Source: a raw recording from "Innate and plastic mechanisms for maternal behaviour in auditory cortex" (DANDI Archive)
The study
The authors imaged calcium in excitatory or inhibitory neurons of the auditory cortex of female mice while playing pure tones, recorded pup distress calls and calls morphed in tempo, to ask how much of the cortex's sensitivity to pup calls is innate and how experience with pups and oxytocin affect it.

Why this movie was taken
It is a baseline session in a pup-naive virgin C57BL/6 female, before co-housing with a mother and litter. Pure tones in half-octave steps were played; tone times and identities are not stored with the clip. In vivo two-photon imaging of a calcium indicator (type not recorded) in excitatory neurons; a cell brightens as calcium rises with firing. One grey panel, single channel; scale and depth not recorded. About 3.9 frames per s; the clip lasts 59.14 s (232 frames), cut from raw frames 942-1175 of 1450, so its 0 s is not the start of the recording. Running mean of 3 frames (0.8 s) and light spatial smoothing blur fast changes; contrast is fixed (gamma 0.7). No correction for motion or bleaching, so shifts of the whole picture or focus may occur. The view may be rotated or mirrored.

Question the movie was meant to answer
Which excitatory neurons, if any, change in calcium signal during the tone session, and when and how strongly?

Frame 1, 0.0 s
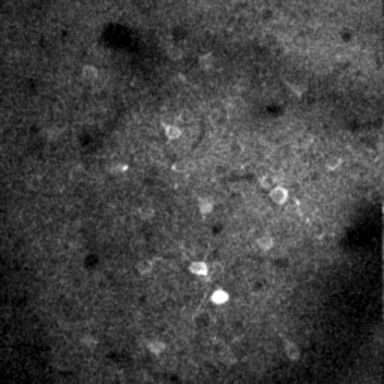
Excitatory neurons of a pup-naive female's auditory cortex sit here in a felt of dendrites and axons, fed by blood vessels that exclude the indicator and appear as dark gaps. Sound normally reaches such cells through thalamic and local cortical synapses. When they spike, voltage-gated channels admit calcium, which the indicator binds, so the soma brightens quickly and fades over about a second or more as calcium is pumped out. Half-octave tones probe which frequencies drive each cell, before any experience with pups.

At this moment perhaps a dozen or two somata stand out from a diffuse neuropil glow, most of them only faintly. Several, clearest in the round cell right of centre, form a bright rim around a dimmer interior, as expected when the indicator stays in the cytoplasm and out of the nucleus. An angular cell in the lower centre is brighter and extends thin processes, probably dendrites. The compact cell just below it is filled throughout and saturated; it may be firing strongly, but heavy expression or poor health with indicator in the nucleus is equally plausible. One frame cannot separate resting calcium from indicator level, so no cell can yet be called responsive; only brightening and decay relative to this baseline will show that.

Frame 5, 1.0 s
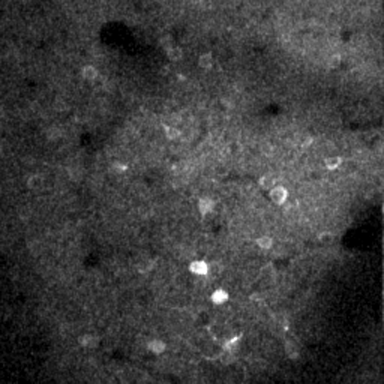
The angular excitatory neuron in the lower centre probably fires a burst, as part of a rise shared by several cells. Calcium increases in its soma and dendrites together over the first half second: the dim interior fills in, and processes above and below the soma light up, as expected if spikes spread back into the dendrites and open calcium channels there. By 1.0 s the dendrites have faded while the soma, now past its peak, stays bright. Thin dendrites can clear calcium faster than a soma because they have more membrane per volume, but a small focus change could also have dropped them from view.

The neuron above centre, a ring-shaped soma on the far side of the large vessel and a small bright body level with the cup-shaped cell brighten with it, peak near 0.3–0.5 s and are falling by 1.0 s; a branched process near the bottom follows, peaking near 1.0 s. Shared input, from a tone or spontaneous network activity, could explain this. The cup-shaped cell at right brightens only slightly and may be sliding into focus. The saturated cell shows no rise; its clipped core shrinks by more than half, so it is probably clearing calcium from earlier spikes. Without tone times, none of this can be called tone-evoked.

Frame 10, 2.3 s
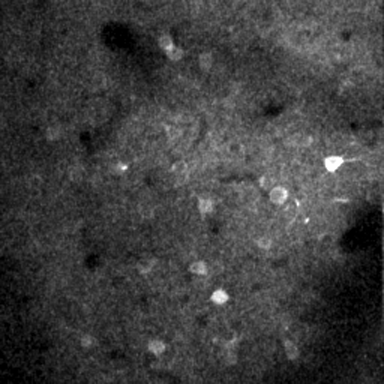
The cup-shaped excitatory neuron at right is now very probably firing a strong burst. Its soma brightens abruptly from about 1.3 s and is still filling toward saturation at 2.3 s, while a process leading away from it lights up. That revises the earlier suspicion of a focus shift: the soma keeps its place and the round neuron nearby does not brighten with it. Averaging stretches the rise and clipping hides its top, but a climb lasting a second suggests repeated spikes that outpace calcium removal.

Meanwhile the angular neuron declines steadily, and its dim interior reappears by 2.3 s, as expected when firing stops and calcium is pumped out. The compact cell also dims, leaving saturation by about 2.0 s, so its starting brightness was at least partly a calcium load. Beside the large vessel, one soma brightens until about 2.0 s and then fades as its neighbour rises, though a small focus change could contribute to this swap. Short neurite segments near the round cell, and another by the right-hand dark region, light up from about 2.0 s; their parent neurons are unclear.

Activity has become staggered, some cells falling as others start, and its link to tones remains unknown.

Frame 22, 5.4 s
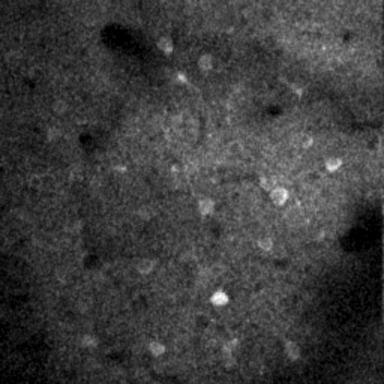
A neuron or stretch of thick dendrite near the large vessel probably fires a brief burst. Barely visible at 2.3 s, its small bright body and branching process light up by 2.8 s and peak near 3.3 s, when fainter segments beyond them also brighten. They then fade over about two seconds. Such a shared rise fits spikes invading one cell's branches, although the small body may be only the edge of a soma.

Other activity overlaps it closely. The cup-shaped neuron and the paired segments near the round cell peak near 2.6 s, the soma beside the vessel and a small bright body farther out near 2.8 s, and the small ring-shaped neuron touching the round cell near 3.8 s; all then fade, and the cup's dim interior returns. The compact cell, just below saturation at 2.3 s, fills again to a peak near 3.8 s with a short dendrite lit above it, showing that it still responds, and the branched process near the bottom brightens a second time near 4 s. The angular neuron blurs and is lost against the neuropil by 3.8 s, through falling calcium, defocus or both.

These peaks spread over more than a second, so they form a loose cluster rather than one synchronous event; its cause remains unknown. Faint branches appear near the upper-right vessel gap and right margin near 5 s.

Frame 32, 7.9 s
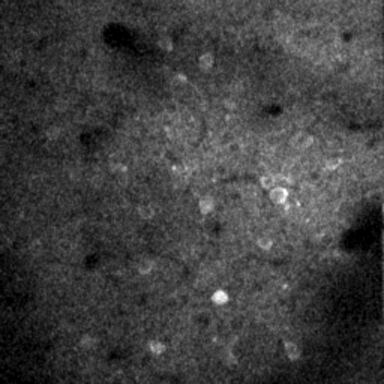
The cup-shaped neuron keeps clearing calcium after its burst. Its soma dims gradually to a broken, faint rim by 7.9 s, a tail of several seconds that suggests a large calcium load, slow indicator or a few trailing spikes, though some defocus may add to the loss. The neuron or dendrite beside the large vessel also continues to fade.

The compact neuron, which had also been clearing calcium, brightens again near 6.4–6.9 s and then resumes its decline, probably after a small burst. A short neurite near the right-hand dark region flashes at about 6.7 s and is nearly gone by 7.4 s. The segments beside the round cell, seen earlier near 2 s, light up again at 7.2–7.7 s; the farther one then fades while spots closer to the soma persist. The round soma changes little, so these probably belong to another neuron, as local dendritic calcium or bouton activity, although focus shifts could change which segments are visible.

By 7.9 s a faint arc emerges beside the round cell, touching the ring-shaped neuron; it could be the rim of a soma or a curved process. Most other somata show no clear response.

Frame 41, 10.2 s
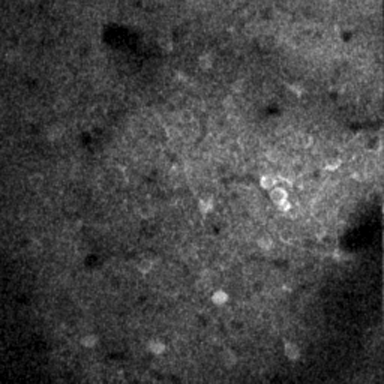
Several excitatory neurons now probably fire almost together in another clustered rise. Between 8.7 and 9.2 s, the ring-shaped neuron touching the round cell brightens sharply along with a curved process, the cup-shaped neuron recovers part of its earlier signal, and branching processes light up near the upper-right vessel gap and at the right margin. They stay bright until about 9.7 s; by 10.2 s most have dimmed, the ring-shaped neuron less than the others. A shared input, such as a tone or spontaneous network activity, could explain this, but tone times are unknown. Focus also shifts here, as the round cell's nucleus sharpens and the rimmed cell below it fills in, so some branches may simply have entered the plane.

The faint arc seen at 7.9 s had faded by 8.7 s and lights again as the curved process of this event, so it is more likely a neurite than a separate soma. At 10.2 s a small body brightens against the round cell where spots lay before, so some of those "segments" may be the edge of a soma. The compact cell dims smoothly, most simply by clearing calcium.

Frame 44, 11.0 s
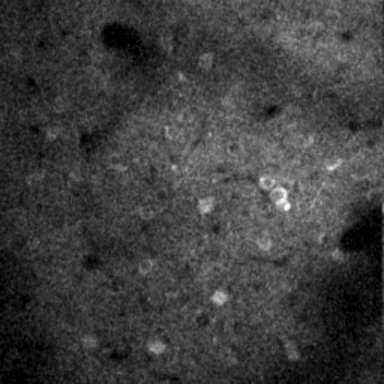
The ring-shaped neuron touching the round cell is probably clearing calcium after the clustered rise. Its soma and the curved process beside it fade steadily from 10.2 s, and by 11.0 s the dim nucleus stands out again inside a fainter rim. The small body on the opposite side of the round cell stays bright as its neighbour falls, so the two are not changing in step. It may still be firing, although the round cell itself barely changes.

Two long, thin neurites, one between the round cell and the right margin and one curving toward the large dark region, stand out at 10.5–10.8 s and are mostly lost by 11.0 s. Calcium could have risen along dendrites or axons of active cells, but the focal plane probably moved too: several distant somata show clearer rims at 11.0 s and one near the bottom changes outline. These neurites are therefore weak evidence for new spiking, and no new shared burst is visible.

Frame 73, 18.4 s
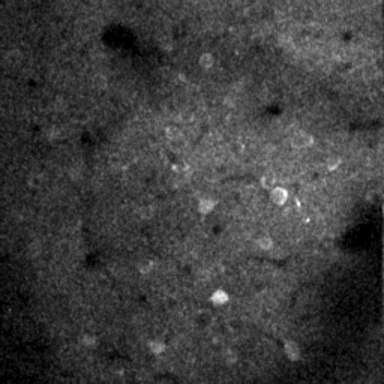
The compact excitatory neuron low in the field very probably fires a strong, sustained burst. Its soma is subdued at 11.0–12.3 s, saturates by about 13.6 s, eases slightly near 15 s and swells again at 16–17 s, then falls by 18.4 s as calcium is cleared. The second swell suggests renewed spiking rather than slow clearance alone. Other somata nearby do not follow, so defocus alone is unlikely. This reversible swing shows that the cell still responds, weakening the earlier suggestion that heavy expression or poor health explained its brightness. Clipping hides the true peaks.

The ring-shaped neuron fades to a low level. The small body against the round cell dims by 11.8 s, brightens briefly again near 12.5 s and is gone by about 13.6 s, just as the two neurite segments beyond it light up together; the three are therefore not active in step. The segments fade, flicker weakly near 16.6 s and brighten strongly again by 18.4 s in the same places. They may belong to one dendrite or axon that is repeatedly active, although a plane moving in and out of it would look similar. Without tone times, neither pattern can be tied to sound.

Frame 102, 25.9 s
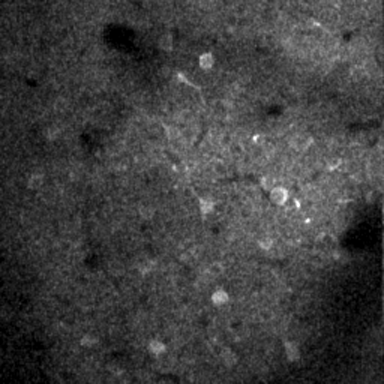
Several excitatory neurons and neurites probably become active together at the end of this interval, in another loosely clustered rise. Between 24.6 and 25.9 s, the round soma near the large upper vessel brightens, as do the small body and process below it, probably those active near 3 s. The two segments beside the round cell, which flashed near 19 and 20.7 s and were gone by 22.0 s, return, and a new bright spot and an upper-right process appear. Shared synaptic input could explain this, but a small vessel gap also blurs, so some processes may have moved into focus.

Repeated activity now better explains the paired segments: they were both present and absent while that gap and the round cell's hollow nucleus looked similar, so focus alone is less convincing. They are probably one dendrite or axon.

The compact neuron probably fires a smaller burst, brightening from 19.7 to about 22.0 s and dimming by 25.9 s as calcium clears. Isolated spots at 22.0 and 23.3 s are too brief to assign to boutons. Tone timing remains unknown.

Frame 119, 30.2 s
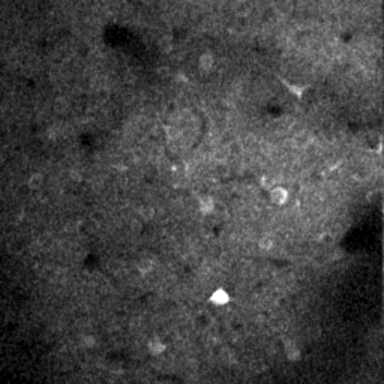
The compact excitatory neuron very probably fires its largest burst so far. Its soma rises from a subdued level at 28.2 s to saturation by about 29 s, and thin dendrites running toward the round cell and out to the side light up with it, consistent with spikes spreading back into the dendrites. Early in the rise a bright rim surrounds a dimmer centre, probably a nucleus free of indicator, which further weakens the poor-health reading. The dendrites fade from about 29.7 s while the soma stays saturated through 30.2 s, through faster dendritic clearance, a focus shift or both.

The earlier clustered rise has decayed: the round soma near the upper vessel and the small body below it fade. The paired segments disappear by about 27.4 s and return at 28.7–29.4 s alongside this burst, but they were also bright when the compact neuron was dimming, so they probably belong to another cell.

From 29.7 s the branched structure near the upper-right vessel gap and the fork at the right margin brighten together, as they did near 5 and 9–10 s. Their repeated pairing makes renewed calcium entry more likely than a chance change of focus, and they may be dendrites of one cell.

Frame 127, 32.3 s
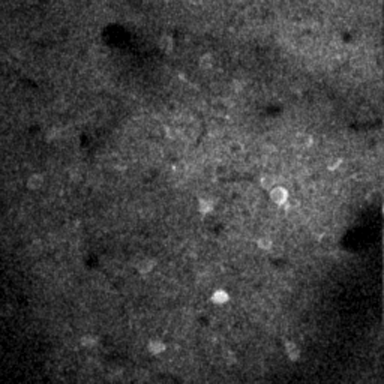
The compact excitatory neuron is now clearing calcium after its burst. Its soma stays saturated through about 31.2 s, then dims steadily and is just below clipping at 32.3 s, so its spiking has probably stopped or slowed.

As it falls, the small body against the round cell probably has a brief transient of its own: it emerges at 31.2 s, peaks near 31.5–31.7 s and is fading by 32.3 s. The round soma's rim brightens only slightly, so the body more likely belongs to a neighbouring cell or dendrite than to the round cell.

The branched structure near the upper-right vessel gap and the fork at the right margin decline together over about a second, from 30.2 to 31.2 s. A nearby curved vessel softens for a moment but is sharp again by about 31.5 s without the branches returning, so calcium clearance explains their loss better than defocus, although focus may have quickened it. No new clustered rise is evident.

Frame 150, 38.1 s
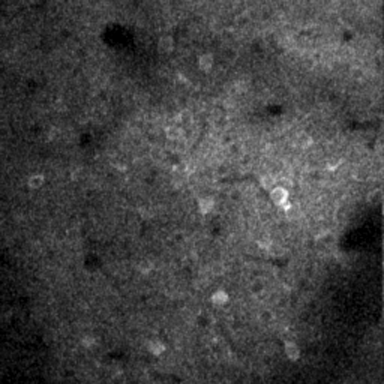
The small body against the round cell and the two segments beyond it light up almost together, but soon fall out of step. All three are faint or absent at 33.3 s and form a bright line by 34.3 s, which could be parts of one dendrite or axon weaving through the imaging plane. The body then dips near 35.1 s as the segments rise to their peak at 35.1–35.6 s, and recovers to its own peak near 36 s as they fade. Alignment alone is therefore weak evidence for one neurite: they may be separate structures, or parts of one with local calcium entry. The round soma's rim changes much less, so this cell is probably not the source.

The outer segments are nearly gone by 36.6 s; the body dims until about 37.5 s and brightens again by 38.1 s, through renewed calcium entry or small focus changes.

The compact neuron continues to clear calcium, with a small bump near 35.1–35.3 s that may reflect a few spikes but no large burst. By 38.1 s a distant soma shows a crisper rim while the cell below the round one loses its outline, which suggests a focus shift rather than opposite calcium responses.

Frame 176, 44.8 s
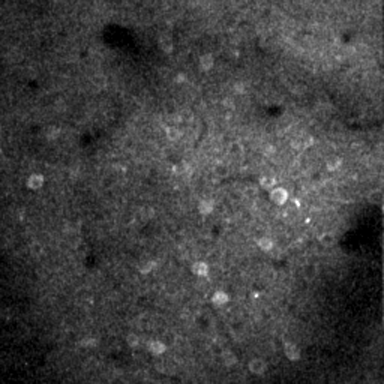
The compact excitatory neuron very probably fires another brief burst. Calcium in its soma is low until 39.9 s, saturates the cell's core at about 40.4–41.5 s and falls through 44.8 s, a fast rise and slow clearance unmatched by its neighbours.

The small body beside the round cell and the two outer segments are bright together at 41.5 s, but the body had been bright since 38.1 s without them. It fades first by 42.5 s, and the segments return alone at 44.8 s. They are therefore more likely separate structures, or parts of one neurite with local calcium entry or shifting focus.

Near 44.3 s several structures brighten at once: the distant ring-shaped soma on the far side peaks at about 44.5 s, isolated spots flash, and a ring-like soma just above the compact neuron, probably the angular neuron last seen near 3 s, has reappeared by 44.8 s. This resembles another clustered rise, but the neuropil brightens briefly across the field and faint rims also emerge near the bottom, so a focus or motion change probably contributes. Any link to tones remains unknown.

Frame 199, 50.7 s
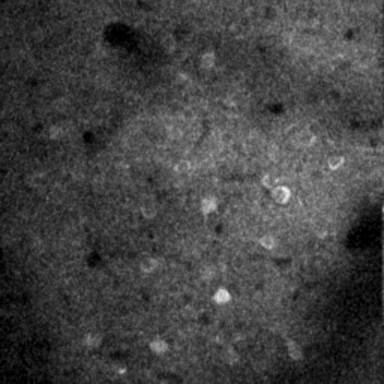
The compact excitatory neuron very probably fires another strong burst. Its soma stays subdued through about 47.1 s, is saturated from about 47.9 to 49.7 s and is falling by 50.7 s as calcium is cleared. Its larger bursts since about 14 s have come roughly 7–11 s apart; a recurring preferred tone or spontaneous firing could produce this, and the clip cannot separate them.

The structures that rose near 44 s subside at different rates. The isolated spot is gone by 45.8 s and the faint rims near the bottom vanish too, as expected from focus. The ring-like soma above the compact neuron peaks near 45 s and then fades over two to three seconds, a decay more like calcium clearance in the angular neuron.

The paired segments dim together by 47.4 s, flash again at 48.1–48.6 s and are nearly lost by 49.7 s, without a matching change in the round soma. The branched process near the bottom, active near 1 and 4 s, rises again near 46.6 s and fades over about three seconds, probably a transient in a dendrite or axon. By 50.7 s the cup-shaped neuron's rim is brighter, but other rims sharpen and the picture has shifted slightly sideways, making a new transient uncertain.

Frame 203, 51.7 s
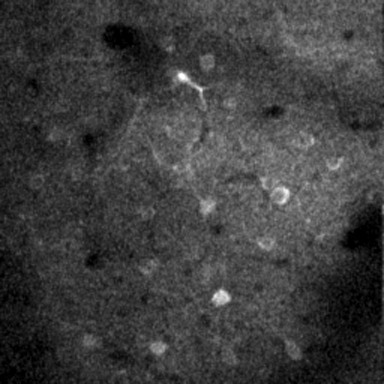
The small body and branching process beside the large vessel very probably fire a strong burst, as they probably did near 3 s and 25 s. The body is barely visible at 50.7 s. It and the stretch out to the fork emerge together at 51.2 s, and by 51.7 s the body is near saturation, with a fainter branch lit beyond the fork. A shared rise fits spikes invading one cell's soma and dendrites, although the body could be a thick dendrite crossing the plane. Calcium spreads too fast at this frame rate and averaging to show where it began.

The focal plane also moves: a curved vessel sharpens below the fork, faint long neurites appear, and a distant ring-like soma breaks up. This may expose more of the branch, but the nearby round soma barely brightens, so focus alone is unlikely.

The cup-shaped neuron's rim shrinks to an arc, so its brightening at 50.7 s was probably focus. The compact neuron stays bright without a new rise.

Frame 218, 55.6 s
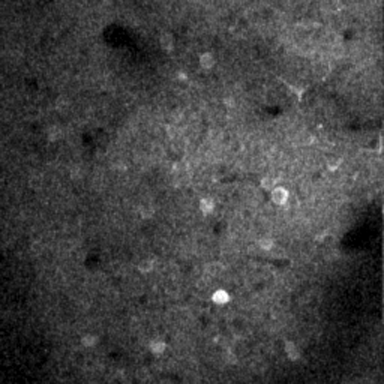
The cell or dendrite beside the large vessel probably stops firing and clears its calcium. It stays near saturation through 52.2 s; by 53.0 s the fork has nearly gone, while the small body fades more slowly and remains faint at 55.6 s. Faster clearance in the thin branch can explain this, although the branch sharpens briefly again near 54.5 s, so small focus changes or trailing spikes also contribute.

As it falls, the soma beside the vessel and the round soma near it brighten modestly to peaks near 53–53.5 s and then dim, the round one rising again near 55 s; weak transients are likely, since the two neighbours do not change in step. The paired segments beyond the round cell flash strongly near 52.2–52.5 s and fade by about 53.2 s. The compact neuron brightens twice, near 53.0 and 55.3 s, reaching saturation each time, probably through renewed spikes before its last load has cleared.

At 55.6 s the branched structure near the upper-right vessel gap and the fork at the right margin reappear together, as near 9 s and 30 s, this time while the curved vessel is fading. That pairing under different focus conditions supports co-active dendrites, perhaps of one cell.

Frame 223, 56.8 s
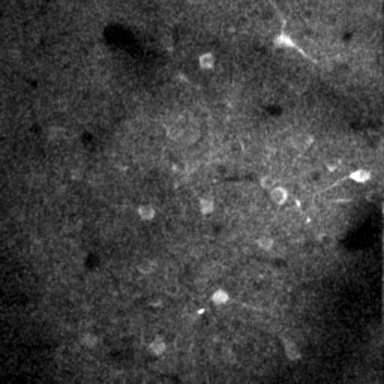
Two excitatory neurons very probably fire strong bursts almost together, making the clearest clustered rise so far. The first, a spindle-shaped cell near the right margin, is absent at 55.6 s. Its soma and a forked process reaching toward the round cell light up from 55.8 s, and by 56.8 s the process fades while the soma stays near saturation. A second cell farther up, with two opposed processes, follows from about 56.1 s. Somata and attached processes rising together fit back-propagating spikes; shared input, from a tone or spontaneous activity, is possible.

The round soma near the upper vessel and a distant ring-shaped soma also brighten between 56.1 and 56.8 s, less strongly. Weak calcium transients are plausible, since the small body beside the round soma does not brighten with it. The paired segments flash from 56.1 s too. The spindle cell's process bends toward them and may be their source, but they have flashed before without this soma evident.

Focus shifts as well, the curved vessel blurring while the upper-right branches fade. The spot and thin process appearing beside the dimming compact neuron are therefore uncertain.

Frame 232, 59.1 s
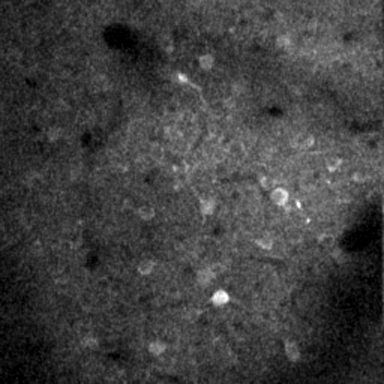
The angular excitatory neuron above the compact cell probably fires a brief burst: its soma and two long dendrites, one sweeping toward the round cell, light up together by 57.6 s, peak near 57.9 s and are mostly gone by 58.9 s, while the soma stays faintly lit. Meanwhile the spindle and opposed-process cells fade by 58.4 s, through clearance and probably some defocus.

The cell or dendrite beside the large vessel then very probably fires again, its body and branch rising from 58.4 s as the compact neuron brightens modestly. The curved vessel sharpens too, so focus may exaggerate the branch. The paired segments, nearly lost at 57.3–57.9 s, return by 58.9 s as the spindle cell falls, which weakens my suggestion that it is their source.

The clip therefore ends with a few strongly active neurons taking turns or briefly overlapping, among many that barely change. Without tone times, none can be called tone-responsive.

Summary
Excitatory neurons of auditory cortex spike when synaptic input depolarizes them. Voltage-gated channels then admit calcium, the indicator brightens, and pumps and buffers return the cell toward rest over seconds. Here a sparse set of neurons did this repeatedly, partly in turn and partly in loose clusters, while most somata, including the round cell, changed little. The angular neuron peaked near 0.5 s, again more weakly near 45 s, and with its dendrites near 57.9 s. The cup-shaped neuron peaked near 2.6 s. The compact neuron was the most persistently active, with large rises near 3.8, 14–17, 29, 40.7 and 48.9 s, smaller ones between, and dendrites lit near 29 s. A cell or dendrite beside the large vessel brightened near 3, 26 and 52 s and was rising again from 58.4 s. Several structures rose close together near 0.5, 3, 9.5, 26, 44 and 56 s. Only the last was denser than expected if each cell kept its own timing, and focus shifts accompanied some of them. Soma and processes often rose together, consistent with back-propagating spikes, although dendritic calcium in vivo can also come from local synaptic input [PMC8979587]. Thin processes usually faded first.

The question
The movie answers this partly. Some excitatory neurons clearly change in calcium. The compact neuron is saturated at 0.0 and 30.2 s but lower at 7.9 and 50.7 s. The angular neuron is bright at 0.0 s and indistinct at 7.9 s. The structure beside the large vessel is faint at 50.7 s and bright, with its branch, at 59.1 s. The spindle-shaped and opposed-process cells have one strong transient each, peaking near 56.5 s. Strength is only relative: clipping hides peaks, and focus shifts distort weaker changes. Without tone times or identities, neither responsiveness nor frequency preference can be assigned, and apparently silent cells may prefer other tones.

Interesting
1. The compact neuron's larger bursts recur at irregular intervals, with slow decays between. In a pup-call recording of the same field the same cell again bursts repeatedly, so its activity is not specific to tones; it may fire spontaneously, respond broadly or be abnormally excitable. Neurons with GCaMP-filled nuclei behave abnormally in mouse cortex [PMC9699699], but a dim centre early in its 29 s burst argues against that here. I am confident in the repeated transients, not the cause. Aligning the full recording to sound times, and comparing silent sessions, would separate these; later imaging would check its health.

2. The paired segments beyond the round cell flash about a dozen times (bright at 59.1 s, weak at 30.2 and 50.7 s), nearly always together and without a matching somatic change, and do so again in the pup-call recording. The small body between them and the round cell follows its own course here. The pair may be one axon or dendrite of an unseen cell. Confidence is high for their joint activity, low for identity. Fast volumetric imaging with sparse labelling could trace the parent.

3. About eight structures begin to rise within 1.3 s near 56 s, a coincidence that arises in only about 2% of random time shifts of these traces, suggesting shared sound-driven or spontaneous network input. The structures were chosen because they were active, so confidence is high for overlap and moderate to low for coordination. Motion-corrected traces of all cells and simultaneous locomotion or pupil recordings would test this.

